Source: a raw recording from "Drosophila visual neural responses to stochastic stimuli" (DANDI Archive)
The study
The authors use two-photon imaging of optic lobe neurons in living fruit flies viewing visual stimuli, and manipulate single cell types, to ask how input timing affects the speed tuning of motion detection. T4 (light edges) and T5 (dark edges) are direction-selective; T4 receives excitation from Mi1 and Tm3 and inhibition from Mi4 and CT1.

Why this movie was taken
It is one of many recordings across genotypes, not chosen for its content. This female fly (T4T5_GC6f_Mi4_TNT) has Mi4 synaptic output blocked by tetanus toxin; T4 and T5 express GCaMP6f, brighter as calcium rises (930 nm excitation). Left: fluorescence, fixed contrast. Right: dF/F against each pixel's 25th percentile in the clip, -93.6% (black) to +514.3% (white), dim pixels damped. The 195 frames, 0 to 59.69 s, each average 4 raw frames (1-780 of 12762) at a stated 13 Hz; the series header says 3 Hz, taken as an error. Frames appear already motion-corrected; 165 raw frames shifted over 8 px were moved back, so black margins and jumps may occur. Smoothed 1 px, enlarged 2x. Stripes or uniform flicker are probably stray stimulus light. Scale, orientation and the stimulus during this clip are unknown. Individual structures are not labelled.

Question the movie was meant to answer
With Mi4 output blocked, does calcium in T4 and T5 neurons change during the session, and if so where and when?

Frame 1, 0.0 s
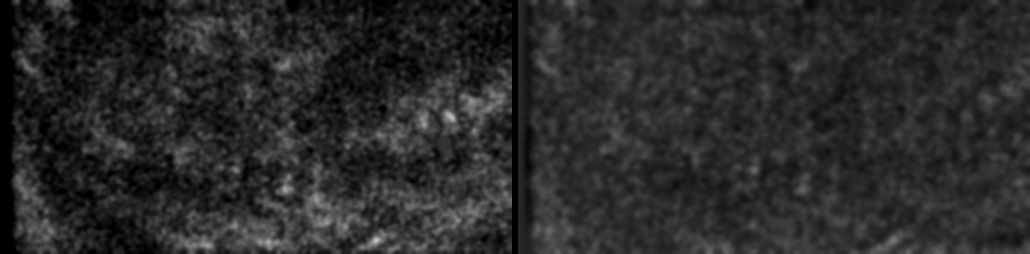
T4 and T5 neurons, the fly's first strongly direction-selective motion detectors, carry GCaMP6f here, so their brightness follows calcium in the dendrites, axon terminals or cell bodies that lie in the imaging plane. Each T4 cell compares light-edge signals from neighbouring points in visual space. Mi1 and Tm3 excite it, while Mi4 and CT1 inhibit it from an offset position, and this arrangement is thought to help set direction and speed preference. T5 does the equivalent job for dark edges through a different set of inputs. Tetanus toxin in Mi4 cleaves synaptobrevin and stops vesicle release, removing one inhibitory arm onto T4. The experiment asks how T4 responses change without it; T5 should be affected less directly.

At the start the population looks quiet. Dim, patchy GCaMP6f signal fills loose bands of neuropil, with a few brighter spots in one band that are probably terminals or neurite swellings with more indicator or higher calcium. Most dF/F is close to each pixel's own baseline, with only weak, scattered elevations near the noise, so those spots are mostly standing brightness rather than a strong response. T4 and T5 cannot be told apart here, and one frame cannot show whether losing Mi4 has raised resting calcium.

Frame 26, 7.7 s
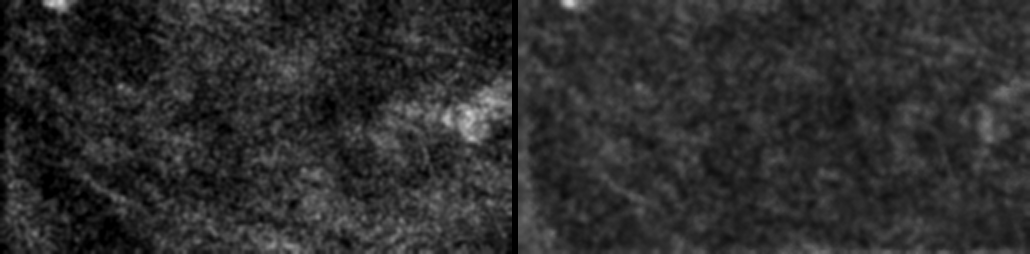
T4/T5 tissue brightens across the whole field by roughly a fifth within the first 0.3 to 0.6 s, then relaxes by about 1.8 s. The two other Mi4-blocked flies in this dataset show the same early lift, so it is probably tied to the start of the recording or stimulus. It may mix calcium with stray stimulus light.

A small cluster of processes in the brighter neuropil band then brightens slowly, is strongest from about 3.4 to 5.5 s, and partly fades by 7.7 s, while most surrounding neuropil stays steady. GCaMP6f usually decays in well under a second to about a second after brief activity, so a real rise this long would need continuing input. The other flies show no comparable event at this time, so spontaneous drive or slow drift in depth fits better than a shared stimulus.

The brain is probably also moving slightly through the imaging plane. Fine neurites slip in and out of view, and the cluster changes from compact clumps to a diffuse patch and back, so some brightening may be different processes entering focus. A compact spot at the imaged edge, bright from 1.2 s onward, has the same ambiguity. Nothing here ties the cluster to the loss of Mi4 inhibition.

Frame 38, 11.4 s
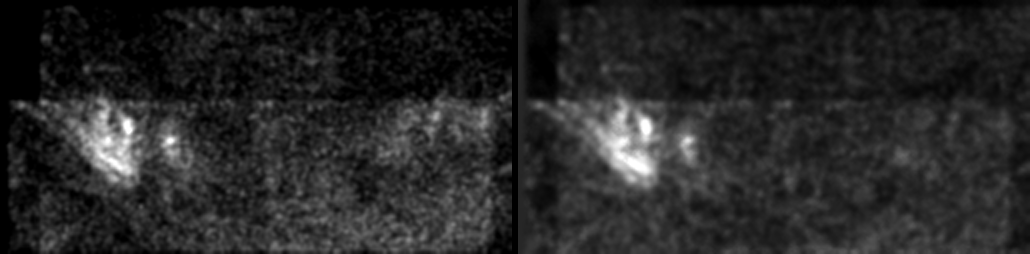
After a quiet stretch, a group of T4/T5 processes switches on abruptly, probably in response to the visual stimulus. The neuropil stays near baseline from 7.7 to 10.8 s, so the earlier cluster rise does not develop further. At 11.1 s a streaked clump lights up in neuropil that had been dim, while the familiar outer band still lies in its usual place. By 11.4 s the clump is brighter and has a smaller neighbour. GCaMP6f can rise this fast when calcium enters processes that were already there.

Five other flies in this dataset, two with the same Mi4 block and three controls, also show local bursts at about this time. One fly's struggle could not be timed to the others, but a stimulus shown to all of them would be, although it is not recorded here.

The sharp seam and empty margin at 11.4 s show that large frame shifts were applied, and some tissue movement may accompany the response. Yet the clump is already lit before the seam appears, so the shift did not bring it into view. Because control flies respond at the same time, the response cannot be assigned to lost Mi4 inhibition.

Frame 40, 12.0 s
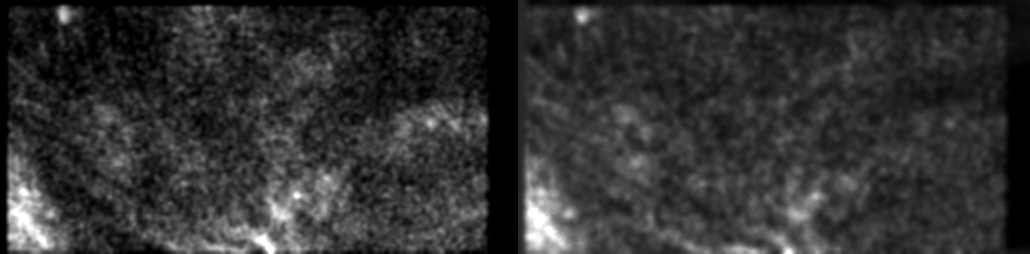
The T4/T5 response moves on to other processes instead of persisting where it began. The streaked clump peaks at 11.4 s and fades by 12.0 s, about as fast as GCaMP6f can report calcium clearance. By then a densely labelled strip at one side of the imaged area is strongly lit, and bright thin processes appear in the lower neuropil, further toward the outer band. T4 and T5 map visual space in order, so different groups responding in turn is what a moving edge would produce. Other flies in the dataset show bursts and a brightening side strip at about the same time.

At 11.7 s a large frame shift removes part of the view, but what remains of the outer band keeps its place, so this is probably mostly a fault of the stored alignment. Some real movement cannot be excluded. The arched neuropil itself changes little, so the response is local rather than simultaneous across the population. The compact edge spot reappears apart from the clump, so the two are separate structures. The same sequence in control flies gives no reason to credit lost Mi4 inhibition.

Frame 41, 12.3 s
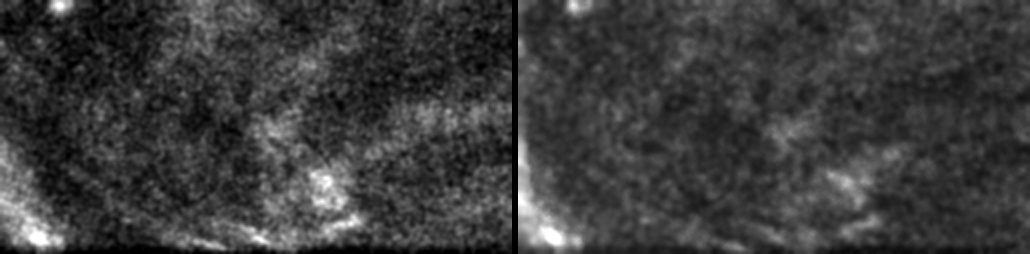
The T4/T5 response continues across the imaged tissue. A compact group of processes below the central neuropil, nearer the outer band, reaches its peak at 12.3 s, about 1.2 s after the first clump lit up. The side strip is still bright but already falling, with its signal further along the edge. A brief response would dim and reshape in this way if successive cells along the strip were driven in turn. Tissue sliding into view could change the outline too, but it would not explain similar timing in other flies.

The strip's identity is uncertain. In a control fly imaged at the same time, a similar strip and a bright arbor light together with a thin fibre between them, so it may hold T4/T5 dendrites or cell bodies joined to their terminals by axons.

The whole field is also brighter than before 11 s. Since this lift includes dim tissue, much of it is probably stray light from the stimulus display, not T4/T5 calcium. The lack of large margins means the bright structures cannot be blamed on a frame shift here. Because orientation is unknown, my earlier "side" means only one side of the imaged area.

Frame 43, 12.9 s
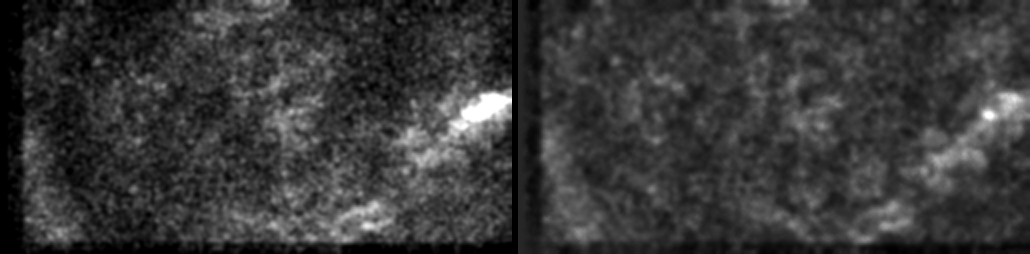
T4/T5 activity sweeps on into the outer band and reaches its far end. At 12.6 s a short segment beside the imaged edge and separate patches along the band's outer arm brighten, and by 12.9 s an intense, elongated patch lies at the arm's end, where the signal is about four times its 12.0 s level. Since 11.1 s, peak activity has therefore crossed most of the imaged tissue from the strip side to the outer arm. The sequence fits neighbouring columns being driven one after another by a moving edge. In other work, T4 responds to moving brightness increases and T5 to decreases (PMC5582866).

The side strip fades toward its earlier level. Another Mi4-blocked fly shows a sweep at the same times, although no large frame shifts were reported in its recording, so displacement alone is an unlikely cause. Drift in focus may still sharpen or blur individual processes.

The field-wide lift persists and is probably stray stimulus light from a brighter display. If so, this is a light edge and the response is mainly T4, but the stimulus is not stored. T4/T5 respond here despite silenced Mi4; whether more strongly than normal cannot be read from this fly.

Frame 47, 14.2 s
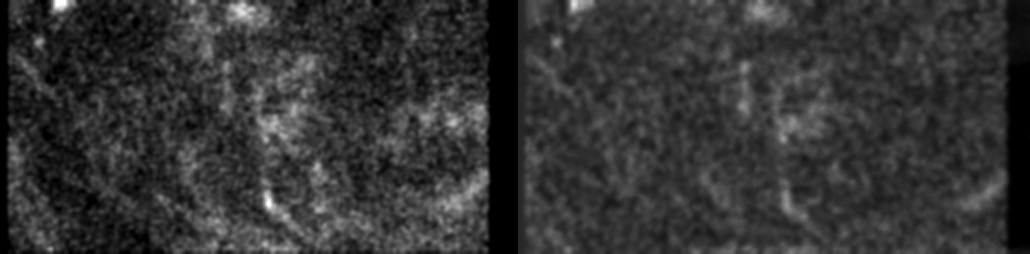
The outer-arm T4/T5 processes return to baseline as the sweep leaves the imaged tissue. At 13.2 s the patch becomes a mass at the arm's end with a compact swelling beside it, and the signal falls steadily to a faint beaded row by 14.2 s. About half the increase is lost in 0.6 s, as expected if calcium entered briefly and GCaMP6f then reported its clearance. No further group lights beyond the arm because it ends at the imaged edge.

The central neuropil behaves differently. It began to brighten at about 12 s and stays raised as a ring of processes, and a thin, kinked neurite sharpens below it. This could be maintained T4/T5 activity, but slow refocusing would look similar. A fine arc beneath the fading row and the returning compact edge spot also suggest some drift.

The field as a whole remains brighter than before 11 s, in dim and labelled tissue alike, which is more like stray light from a brighter display than a population-wide calcium rise. Nothing in the decay identifies an effect of silenced Mi4.

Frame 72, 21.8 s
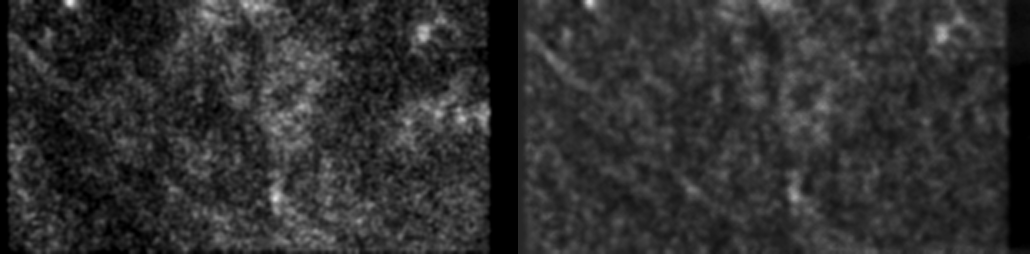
A compact group of T4/T5 processes in the central neuropil stays raised for most of this interval, while no new sweep crosses the tissue. It stands out at 15.4 to 16.6 s, spreads into a faint ring at 17.8 s, is compact again at 19.4 to 20.6 s, and is diffuse by 21.8 s. Its level had risen at about 12.3 s with the sweep. Tonic input to a few columns is possible, although its dF/F is modest and the changing outline points partly to focus.

The whole field is also brighter than before the sweep and declines slowly. The lift is similar in dim and moderately bright tissue, as added light would be; a calcium rise should be larger where indicator is dense. A control fly shows a stronger uniform plateau over much of the same time, so stray light from a brighter stimulus display is the likely cause.

Movement in depth remains visible. When the group is most compact, at 20.6 s, the kinked neurite below it is weak, and by 21.8 s a shorter piece is back. An isolated swelling above the outer arm appears at 16.6 s, fades and returns. The outer arm stays near baseline, and no effect of silenced Mi4 can be identified.

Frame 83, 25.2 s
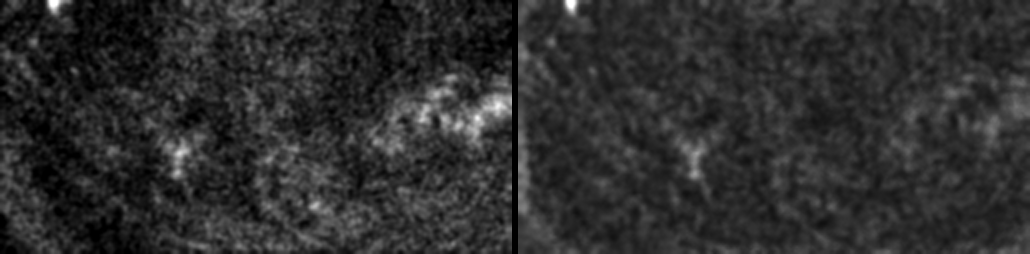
A second, weaker round of T4/T5 activity runs through the imaged tissue. From 22.2 to 23.1 s a slanted strip of the central neuropil and the kinked fibre below it, probably an axon or cell-body fibre, brighten together. At 23.7 s a branched cluster on the side away from the outer arm more than doubles within one 0.3 s frame, then falls by about half in the next 0.3 s and lingers as a dim Y through 25.2 s without moving. At 24.3 s the inner end of the outer band brightens, and the outer arm is brighter and more extensive by 25.2 s.

A sudden rise, quick decay and fixed position are what GCaMP6f would show for a burst of calcium in one arbor. Other flies, including controls, also have local bursts at 23 to 25 s, which again points to the stimulus. Movement still contributes: at 23.4 s the fibre breaks into short parallel pieces and the neuropil smears.

Unlike at 12 s, the side strip does not light up, here or in three other flies. The field-wide background is now falling, most clearly in a control fly. A dark edge driving mainly T5 would fit, but that is a guess. No Mi4 effect can be identified.

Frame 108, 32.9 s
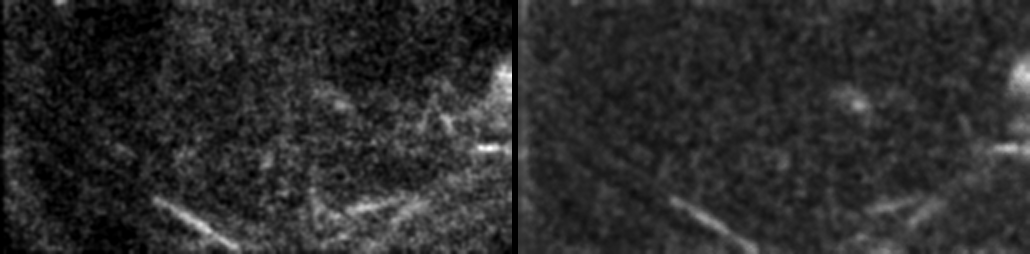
T4/T5 responses subside, a fibre sharpens in the quiet tissue, and a new round of activity begins at the outer arm. A straight neurite, perhaps an axon or cell-body fibre, appears near the fading Y-shaped cluster by 25.8 s and keeps nearly the same position through 32.9 s. Its end bead is bright at 27.7 and 30.5 s but not at 28.9 or 31.7 s, when a patch in the upper central neuropil is stronger. Small movements in depth explain this exchange more easily than calcium does.

The outer arm dims through 30.5 s, and the field-wide background also reaches a low level by about 28.6 s, as it would if the stimulus display had darkened.

New signals then build in order. A short upright process near the outer arm's end appears by 31.4 s, a short straight segment at the imaged edge by 32.3 s, oblique fibres by 32.6 s and a bright mass at the arm's end by 32.9 s. Other flies also show activity beginning at about 33 s, so these are probably processes responding to the stimulus, although some may also be coming into focus. No effect of silenced Mi4 can be identified.

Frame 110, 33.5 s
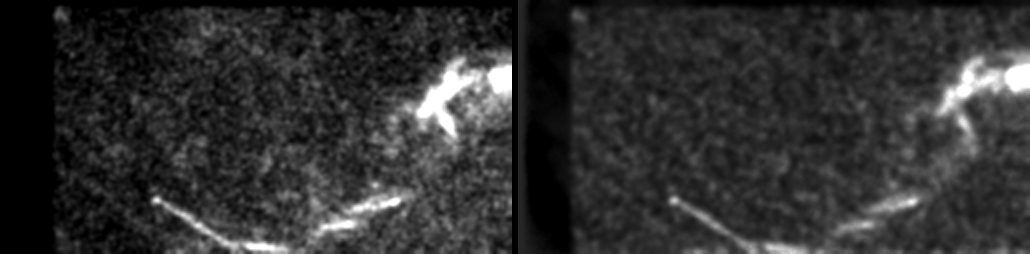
T4/T5 processes near the outer arm respond strongly, and a thick, branched process lights up within about 0.3 s. At 33.2 s the neighbouring mass brightens, and by 33.5 s the branches extend from it, one lying where a short slanted piece was already visible. The signal there has doubled since 32.6 s, a rate GCaMP6f can report when calcium floods an existing arbor. The oblique fibres lengthen and a new segment continues the straight fibre, so several labelled processes are active or better focused together.

The straight fibre has not moved appreciably, although a wide empty margin shows that a large frame shift was applied. Sideways displacement therefore cannot explain the branches, and the shift may be an alignment error provoked by the changing bright pattern. Some change in depth remains possible.

Strong local bursts occur at nearly this time in five other flies, including three controls, which makes a response to the shared stimulus the better reading. Such timed brightening also argues against autofluorescent trachea. Unlike the sweep at 11 to 13 s, this one starts at the outer-arm side. No effect of silenced Mi4 can be identified, since control flies respond too.

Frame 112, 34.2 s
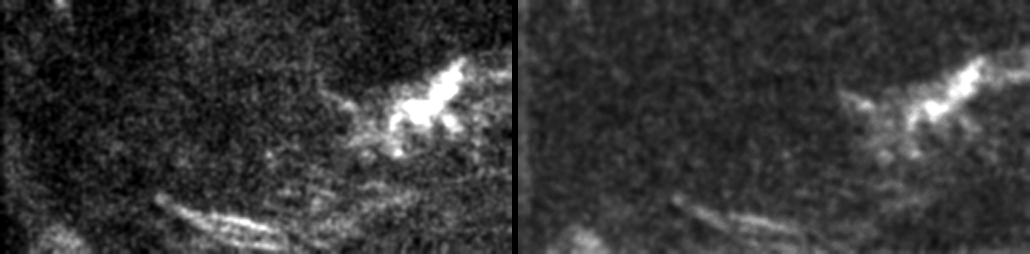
The branched T4/T5 process is at its strongest, and activity spreads inward from it. At 33.8 s its trunk thickens and a curved arm ending in a small swelling lights up, while the neighbouring mass at the arm's end shrinks to a strand. By 34.2 s the trunk remains near peak, the earlier side branch has weakened, and a separate oblique piece and a faint haze lie beyond the new arm. Processes nearest the outer edge thus dim as those further inward light, as retinotopic cells would if an edge were moving across the eye.

The straight fibre stays in the same place through 33.8 s. By 34.2 s its far part becomes two parallel strands and the oblique fibres fade to wisps, so focus may also be changing or neighbouring axons may be switching on and off. A diffuse patch appears at the side where the strip lit up during the first sweep.

The field-wide background is rising again as well, as it did at about 12 s; stray light from a brightening stimulus display would explain that. The swelling, haze and rapid time course favour a neuronal arbor over trachea. No effect of silenced Mi4 can be identified.

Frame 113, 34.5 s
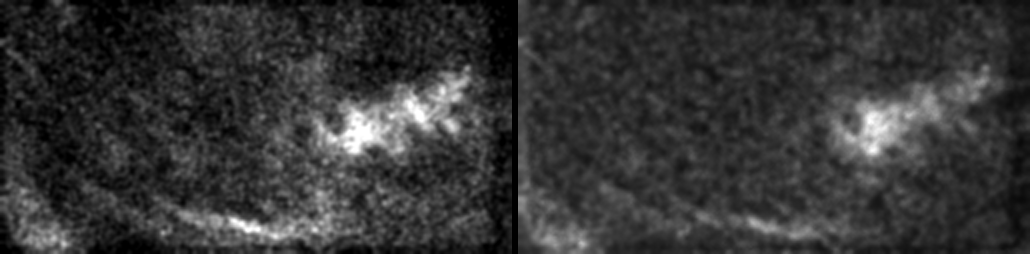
T4/T5 activity leaves the trunk of the branched process and passes into finer branches or terminals further inward. By 34.5 s the trunk has broken into dim clumps and a broad, granular patch is brightest at its inner end, near where the curved arm and oblique piece were. The signal in the trunk region falls by about a quarter within 0.3 s while the inner region rises. This is a further inward step of the sweep that began at the outer-arm side, and the granular texture makes a neuronal arbor more likely than trachea.

The sharp outlines of the trunk and arm are lost as well as dimmed, so some movement, or averaging across it, probably adds blur. The straight fibre also changes to one bright segment with a faint extension, from a shift in depth or from signal passing between neighbouring axons. A thin empty margin returns.

The diffuse patch at the opposite side spreads. Other flies are still active at this moment, including one control whose arbor and side strip are joined by two brightly lit fibres. No effect of silenced Mi4 can be identified.

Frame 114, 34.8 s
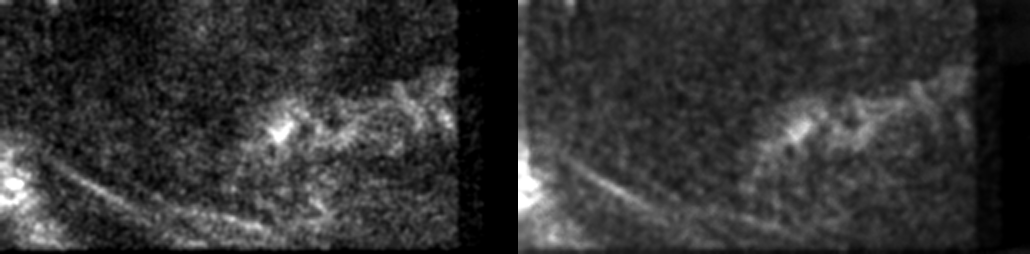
The T4/T5 sweep continues away from the outer arm, and the side strip lights up. The granular patch thins to a dim, arched strand whose brightest clump lies further toward the straight fibre, while the trunk region is nearly back to its pre-burst level. The inner group in the central neuropil peaks at this moment. A shift in the position of activity with decay behind it is what a passing edge would produce in retinotopic columns.

At the fibre's far end, where there was a diffuse patch, a very bright mass with a small dark centre appears. It lies in the strip that lit at about 12 s, and that strip stayed dark in the weaker round at 23 to 25 s; three other flies show the same pattern. A structure driven by only one kind of stimulus, perhaps light edges, could be the T4 dendrite layer, but that is a guess. The dark centre could also mark cell bodies, since GCaMP6f is largely excluded from nuclei.

The wider empty margin and the fibre's new, steeper segment show that alignment or depth has also changed, so exact shapes are unreliable. No effect of silenced Mi4 can be identified.

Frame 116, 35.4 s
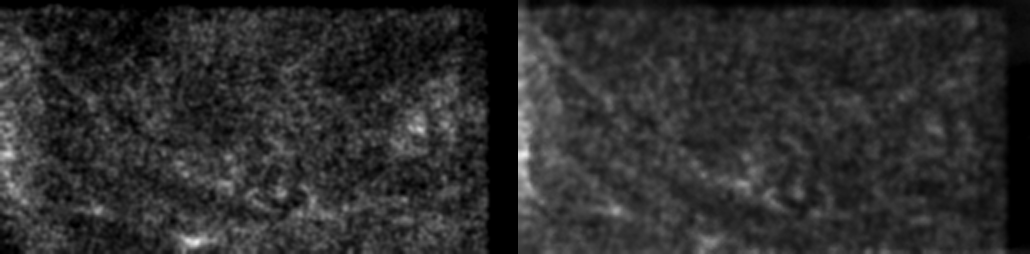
The T4/T5 response is finishing near the outer arm and persists only at the strip side. At 35.1 s the arbor is reduced to a short strand ending in a very bright, compact swelling, with a second small piece beside it, and by 35.4 s all three are gone. The swelling is probably a terminal with a last brief calcium burst, since GCaMP6f can lose much of its signal in 0.3 s, although a change of focus could remove it as quickly.

The side mass splits into several spots and then fades to a strip, so its dark centre is only weak evidence for a cell body. Since 33.5 s, peak activity has crossed the tissue from the outer arm to this strip in roughly 1.5 to 2 s. That is the reverse of the sweep at 11 to 13 s, as expected if an edge passed the other way across the eye.

The straight fibre breaks up and is replaced by a fainter, steeper line, so the brain or the frame alignment is still shifting. A patch near the outer arm shows only weak dF/F. No effect of silenced Mi4 can be identified.

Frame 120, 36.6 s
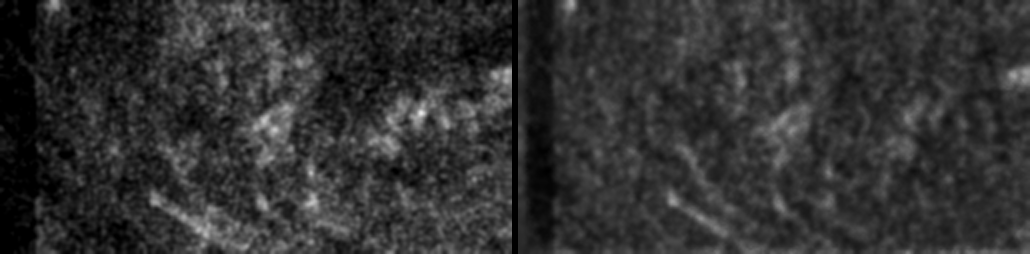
The T4/T5 sweep ends in a bundle of fibres at the strip side, and the tissue returns to its usual appearance. At 35.7 s several parallel streaks, probably T4/T5 neurites running together, are bright beside the strip. They shorten and dim by 36.0 s and are gone by 36.3 s. Fibres at the corresponding side light during the same sweep in other flies, so a brief calcium signal is likely, though the change of empty margin as they go leaves displacement possible.

The outer arm re-forms as a long, granular band by 36.6 s with mostly near-baseline dF/F, as standing indicator would. The central group stays modestly raised from 36.0 to 36.6 s, as it did after the first sweep, and a straight fibre and small processes below it sharpen.

The whole field remains brighter than at 32 s. As after the sweep near 12 s, this is better explained by stray light from a brighter display than by a population-wide calcium rise. With two sweeps in opposite directions, the fly's T4/T5 cells are evidently responding without Mi4 output, but the strength of that response cannot be compared with normal here.

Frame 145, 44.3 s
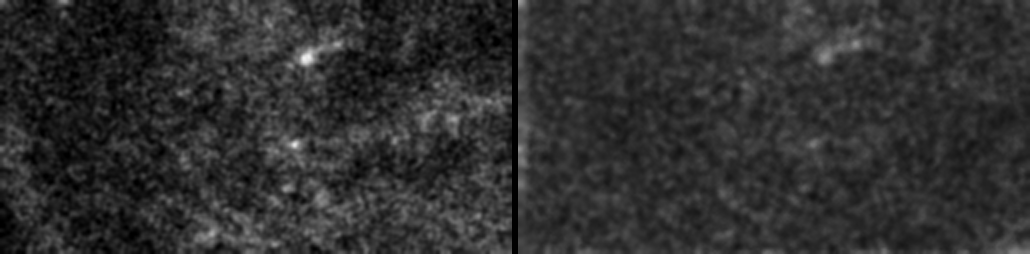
A T4/T5 process at the edge of the upper central neuropil either gains calcium locally or comes into focus as the brain wanders in depth. A weak patch was there at 36.6 s, was indistinct from 37.8 to 40.6 s, and returns by 41.8 s. It is a compact swelling with a tail by 42.2 to 42.5 s, elongates at 43.1 s, is a bright swelling again at 43.7 s, and is dimming at 44.3 s. This rise and fall over more than 2 s is slower than the bursts near 12 and 34 s. It does not coincide with a shared burst in the other flies, so an isolated local rise or slow drift is more likely than a stimulus-driven sweep.

The straight fibre favours changing focus. It is sharp at 37.8 s, a faint blur at 39.1 s, sharp at 40.6 and 42.5 s, thin at 43.1 s and gone by 43.7 s, with little change of position while visible.

The central group stays modestly raised until about 42 s, then fades, and the field-wide background declines over the same period. Both follow a course like that after the first sweep. The outer arm stays near baseline, and no Mi4 effect can be identified.

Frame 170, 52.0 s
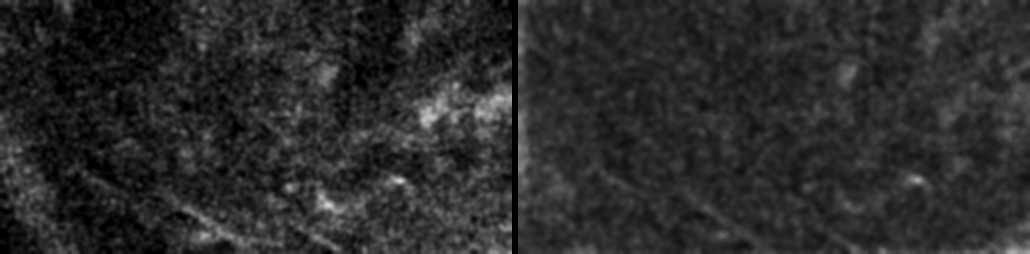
A fourth, weak round of T4/T5 activity probably passes through the tissue at 46.8 to 48 s. Two spots, one at the imaged edge and one below the central group, are bright at 46.8 s. At 47.4 to 47.7 s the straight fibre and a parallel neighbour light up strongly over a long stretch, then fade almost completely by 48.3 s. Other flies show local bursts at about 47 s, so a response to the shared stimulus is likely. The large empty margin at 47.7 to 48.0 s means that movement or realignment may also have exposed more of the fibres. As in the round at 23 to 25 s, the side strip does not light up, which again would fit a dark edge driving mainly T5.

The spot below the central group dims at 47.4 to 48.0 s, returns in nearly the same place by 48.3 s and persists to about 51.7 s before weakening. By 50.8 s a thin arc joins it to a smaller swelling, so the two probably lie on one neurite. Repeated calcium entry is possible, but parallel oblique fibres sharpening from 49.5 to 52.0 s show slow drift. The outer arm brightens with near-baseline dF/F, and no Mi4 effect can be identified.

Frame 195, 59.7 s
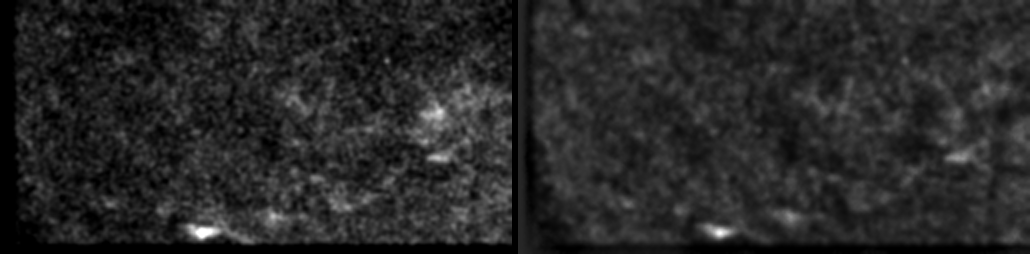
One T4/T5 process at the edge of the upper central neuropil is mainly switching in and out of focus. It builds from 53.2 to 53.8 s, vanishes at 54.5 s, is back at 55.1 s, is brightest at 55.4 to 55.7 s as a swelling with a tail, and is gone by 56.3 s. Each time it vanishes, the imaged-edge spot brightens (54.5 to 54.8 s and 56.3 s) while the oblique fibres and neighbouring neuropil lose detail. An exchange this abrupt between separate structures, with narrow empty margins, is what the brain stepping between two planes would produce. The slower build-up in between could still include a local calcium rise.

A thin oblique fibre replaces the edge spot at 58.5 s. A short process beneath the outer arm brightens at 57.2 s, weakens, and is brightest at 59.7 s; calcium input is possible there.

No sweep crosses the tissue between 53 and 59 s and the outer arm stays mostly near baseline, so the bursts near 12, 24, 34 and 47 s stand apart from this background of wandering focus. Other flies begin brightening again at 58 to 59 s, whereas here the change is slight by the end. The stimulus is not recorded, so no effect of silenced Mi4 can be inferred.

